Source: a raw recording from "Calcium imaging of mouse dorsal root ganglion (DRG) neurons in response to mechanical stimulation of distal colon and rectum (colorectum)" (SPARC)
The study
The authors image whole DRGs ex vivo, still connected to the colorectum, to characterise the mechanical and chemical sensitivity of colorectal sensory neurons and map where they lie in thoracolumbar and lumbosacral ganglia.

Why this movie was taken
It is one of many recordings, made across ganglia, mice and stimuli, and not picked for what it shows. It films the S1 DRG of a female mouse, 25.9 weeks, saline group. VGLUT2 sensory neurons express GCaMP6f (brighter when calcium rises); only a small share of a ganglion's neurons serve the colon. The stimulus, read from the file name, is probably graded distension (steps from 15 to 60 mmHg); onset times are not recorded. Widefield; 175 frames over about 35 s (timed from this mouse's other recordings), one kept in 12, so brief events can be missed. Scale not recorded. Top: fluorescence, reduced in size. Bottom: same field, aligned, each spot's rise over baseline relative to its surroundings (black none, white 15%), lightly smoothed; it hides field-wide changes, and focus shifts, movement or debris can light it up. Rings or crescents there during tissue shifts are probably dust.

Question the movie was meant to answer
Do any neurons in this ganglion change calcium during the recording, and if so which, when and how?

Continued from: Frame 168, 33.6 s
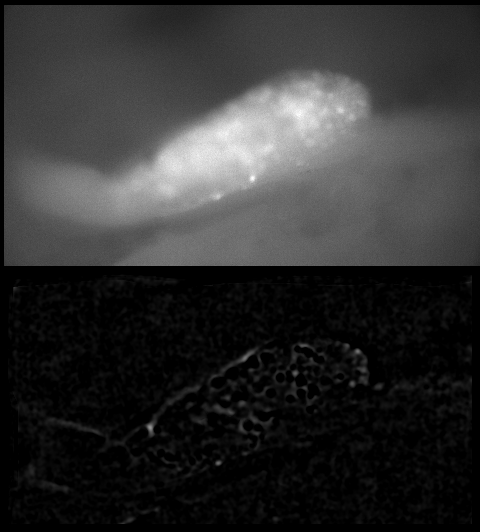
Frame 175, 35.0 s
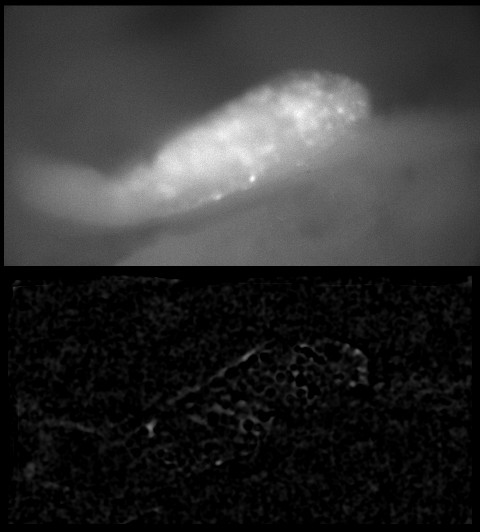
The recording ends with the ganglion resting partway back, as in earlier pauses, and no VGLUT2 neuron shows a calcium rise of its own. From 33.6 to 34.8 s, the dark-centred rims and the margin line change little, so depth recovers slowly at most. At 35.0 s the margin line, the stalk's edge and the rims near the stalk weaken together, but this last frame is grainier, which could blur faint rims.

The rounded-pole spots and the small bright wedge at the stalk junction sink slightly together, while the lower-margin speck stays nearly level. A decline shared with the wedge fits slow settling in depth rather than calcium leaving a few active somata. Four displacements complete a series of the published form, so no further step need follow.

Overall, this movie shows four displacements of the ganglion that probably mark four distension steps, but no convincing S1 responder. The colorectum was probably stretched, so the absence of clear signals means that no strong response occurred in the cells that stayed in focus. Recruitment that was weak, brief, deep, blurred or tonic could be missed, so it does not show that this ganglion is insensitive.

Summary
The S1 ganglion holds the cell bodies of sensory neurons whose peripheral axons reach pelvic organs, including the colorectum. Stretch of the gut wall opens mechanosensitive channels in afferent endings. Spikes that invade the soma admit calcium, and GCaMP6f brightens and then fades over roughly a second or more. Here no VGLUT2 neuron showed that sequence. Dozens of somata stood above baseline from 0.0 s, probably because they were in sharper focus than during baseline, and held level until 8.7 s. The ganglion was then displaced four times, starting at 8.9, 15.5, 21.9 and 28.6 s. Each displacement was held for 5 s and released in a fraction of a second, with pauses of about 1.5 s between them. Published distension in this preparation uses valve-driven steps of 15, 30, 45 and 60 mmHg, 5 s each (PMC6513768), so the movements probably mark the stimulus itself. The marginal row dimmed in the first hold, fell further at 15.5–16.3 s and never recovered, while cells at the rounded pole emerged. Each return left depth only partly restored.

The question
I found no neuron with a convincing calcium change. Elevated somata at 0.0 s have no visible onset and fade together with the nerve stalk and outline. The rims at 21.7, 28.4 and 35.0 s appear with movement and with changes in the ganglion border. Rounded-pole spots rise and fall with a bright wedge at the ganglion's border, so focus explains them better than tonic firing. The pauses near 14, 21 and 28 s are the best test: recruited cells should fade one by one after the tissue stops moving, and none does. In another S1 ganglion of this dataset, single somata rise during similar steps and fade afterwards, so strong responses are detectable in such recordings. Few are expected here, since only about 8% of colorectal afferents recorded in that earlier work lay in S1 (PMC6513768). Responses below roughly 5%, or in deep or blurred cells, or tonic responses that mimic the holds, could be missed, so the ganglion cannot be called insensitive.

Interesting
First, the ganglion's movement probably records the distension (fairly confident): four holds of 5 s recur in another recording of this ganglion, which then stays still, and in other distension recordings. The route, a pull through the nerve or fluid filling that shifts the preparation, is a guess. Logging pressure with the camera, and repeating the steps with the nerve slack or cut, would separate these.

Second, rounded-pole spots and the lower margin gain signal while the crest and marginal row lose it. A depth change of a curved ganglion is likeliest (fairly confident), because the pole turns from haze into resolved cells; tilt may add to it, and stretch-driven tonic calcium is possible. Volumetric imaging with a calcium-insensitive reference, before and after blocking spikes with tetrodotoxin plus a Nav1.8 blocker, would test this.

Third, specks smaller and brighter than most somata lie among the neurons at 0.0 s, and one on the lower margin stays bright to the end. They could be damaged, calcium-loaded cells or autofluorescent pigment, perhaps lipofuscin (low confidence). Spectral imaging, a GCaMP-negative ganglion and a dead-cell dye would distinguish them.

